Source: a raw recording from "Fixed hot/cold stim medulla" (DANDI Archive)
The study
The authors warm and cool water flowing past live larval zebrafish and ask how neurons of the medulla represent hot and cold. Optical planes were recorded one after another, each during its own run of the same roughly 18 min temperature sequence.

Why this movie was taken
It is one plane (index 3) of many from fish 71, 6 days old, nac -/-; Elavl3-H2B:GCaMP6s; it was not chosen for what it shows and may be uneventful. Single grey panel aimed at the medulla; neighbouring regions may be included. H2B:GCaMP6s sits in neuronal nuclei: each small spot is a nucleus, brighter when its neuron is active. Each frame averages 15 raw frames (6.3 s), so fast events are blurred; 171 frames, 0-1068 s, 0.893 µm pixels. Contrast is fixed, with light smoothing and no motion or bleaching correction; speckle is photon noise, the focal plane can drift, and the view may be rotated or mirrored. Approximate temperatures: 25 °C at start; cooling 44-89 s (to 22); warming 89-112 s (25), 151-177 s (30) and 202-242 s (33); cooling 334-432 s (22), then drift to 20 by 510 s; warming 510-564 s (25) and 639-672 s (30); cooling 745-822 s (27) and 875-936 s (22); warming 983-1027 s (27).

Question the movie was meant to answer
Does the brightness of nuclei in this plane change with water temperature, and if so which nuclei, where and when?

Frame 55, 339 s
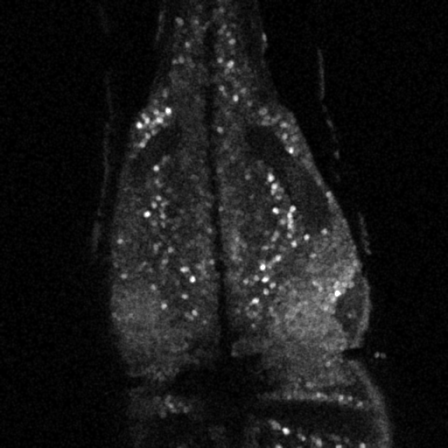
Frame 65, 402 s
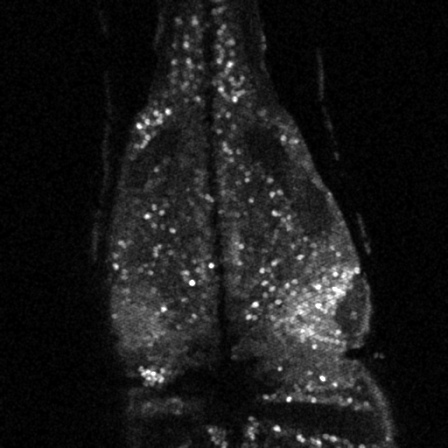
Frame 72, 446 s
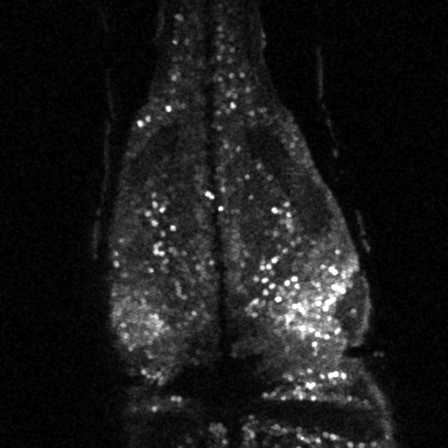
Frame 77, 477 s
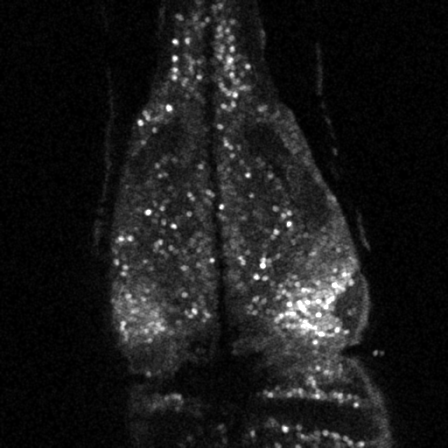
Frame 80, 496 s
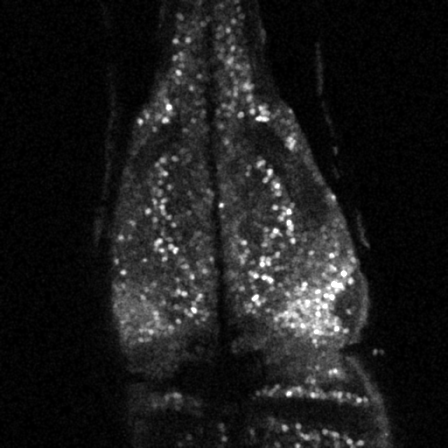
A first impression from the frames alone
Two neighbouring neurons may have opposite temperature preference at the same depth. Seen: one nucleus is bright at 333-402 s (33 to about 25 °C) and inconspicuous by 427-452 s. It is bright again at 779-823 s (about 29 to 27 °C) and weak by 854-880 s. A nearby nucleus beside the midline is not evident at 339 s, stands out at 364-402 s, and stays visible at 446-484 s. It returns at 823-880 s and is bright at 942 s. Both sequences fall mostly within one depth state, so plane jumps do not easily explain the exchange. Inference: a warm-preferring and a cooling- or cold-preferring cell sit within a few nuclei of each other. The notes say no single column cell could be followed through warm and cold; this pair may be an exception. Identity is judged by position on contact sheets, and the midline cell is not obvious in every cold frame.

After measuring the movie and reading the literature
Two hindbrain neurons share cooling activity, then diverge
Two nearby hindbrain neurons in one fish larva were bright together while warm water cooled, and one dimmed sooner than the other, so this pair (2 cells, 2 coolings) does not show opposite temperature preferences.

The first reader saw two nearby hindbrain nuclei trade brightness as the water cooled, and proposed that one prefers warmth and the other cooling or cold. The brightness sequence is real. After local registration both nuclei return to the same places, within about a pixel, in both main coolings. They lie 22.8 µm apart. The column-side nucleus, A, is bright from about 326 to 414 s and from 772 to 848 s; the midline nucleus, B, brightens later and outlasts A both times.

The focal plane moves with temperature. I used planes 1 and 5 of the same fish to build a relative depth index. Large depth steps occur near the start of each main cooling, so first appearance is partly set by focus. The later exchange is not: at matched depth A averages 0.68 at 352-383 s and 0.09 at 459-471 s.

The proposed opposite preference fails for this pair. In cooling 1 both peak in the same frame, 402 s at 25.1 °C; in cooling 2 they are on together at 804-842 s. B is dark in the coldest water at 911-936 and 974-986 s; its bright frame at 942 s belongs to a two-frame pulse. A, supposedly the warm cell, fires in the cold at 496, 923-942 and 973-986 s. Mixed neighbours may still exist elsewhere: two other warm-side nuclei had a cold-side one 10-16 µm away.

What remains is small: in 2 of 2 coolings both cells were on together and A dimmed first. I first read this as membership of a group active in mid-cooling (6 of 157 nuclei), but those windows were set after looking and the warm comparison was at another depth. With depth matched, 4 of 95 nuclei qualify against 1.9 expected (P = 0.096), and B does not. The commoner pattern is brighter in the cold, 26 of 95. Shifting the windows left counts above the simple expectation in this plane, but fish 73, which drifted least, had 0-1. I therefore claim no group.

Cause is untested. Temperature, its rate, recent history and swimming cannot be told apart. Against a simple rule, neither cell is well driven by the first cooling, A differs fourfold at 25-26.4 °C between coolings (depth not matched), and the two cells are almost uncorrelated in the second deep epoch (r 0.10).

No source paper was found; the record gives only the aim. Neighbouring neurons with transient and sustained thermal responses are described in mouse cortex (PMC9946826). This pair adds one modest example.

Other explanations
1. Opposite preference, A warm and B cold (5%). For: A dims before B twice. Against: same peak frame (65); B dark at 911-936 and 974-986 s in the coldest water; A fires in the cold at 496, 923-942 and 973-986 s.
2. A prefers a warm level, B an intermediate one (20%). For: A is brighter at higher temperature within the deep state (r 0.60). Against: fourfold difference at the same temperature (depth not matched). Not testable on warm plateaus, when the plane has moved (Z +0.24 to +0.43).
3. Spontaneous or swim-related activity that happens to fall in the coolings (15%). For: off-stimulus bursts in both cells; only 2 coolings; group count at chance-like level when depth-matched (P = 0.096). Against: same order twice.
4. Axial drift makes the exchange (8%). For: both first appear at or just after depth steps, and depth follows temperature. Against: A on and off at the same Z; a faint centred spot persists when A is dim (z 2.0-5.8); B on at 942-949 s and off at 911-936 s at Z -0.27 and -0.26.
5. Different nuclei in the two epochs (2-3%): centres agree within 1 px, but no stack of depths was available.

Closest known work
PMC9946826 (passages opened): mouse cortex has cool-tuned, warm-tuned and broadly tuned neurons in a salt-and-pepper arrangement, with transient and sustained cooling responses. Same: nearby cells share a thermal drive but differ in response duration. Differs: mouse cortex, short skin stimuli, hundreds of neurons and repeated trials. Left as new: only that one pair in larval zebrafish medulla behaves in a comparable way, on 2 coolings. Fish heat-response papers (Haesemeyer and colleagues) are recalled only; searches did not return them. PMC5025543 was returned, not opened.

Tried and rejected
Whole-frame shifts were too coarse (local y-shift up to about 16 px against 12 px). Background-texture correlation showed depth states without direction; replaced by the plane-1/plane-5 index. An index over 101 nuclei: 2 concordant warm-side, 18 cold-side, 1 discordant; A (0.76/0.39) and B (0.28/0.62) each missed a threshold. Its 2 warm-side nuclei had a cold-side nucleus 10.4 and 16.1 µm away, and in its picture cold-side nuclei lie near A, so mixed neighbours may exist even though this pair is not one. Depth-matched count: cold-brighter 26 of 95 in both coolings against 15.3 by shuffling, the dominant pattern; mid-brighter 4 of 95. Moving the windows by ±20 s gave, for this plane, 10, 8 and 6 of 155-158 against 1.2-1.5; other planes 7, 6, 1 and 3, 4, 1; fish 72 7, 3, 4; fish 73 1, 0, 0. These expectations assume independence of the two coolings, which shared depth shifts break. A check failed on a library argument.
Could processing make it? 6.3 s averaging blurs onsets and order finer than a frame, but A and B part over several frames; 0.8 px smoothing cannot link cells 25 px apart; fixed contrast clips only 0.05% of pixels; the depth shift can and does shape the first appearance.

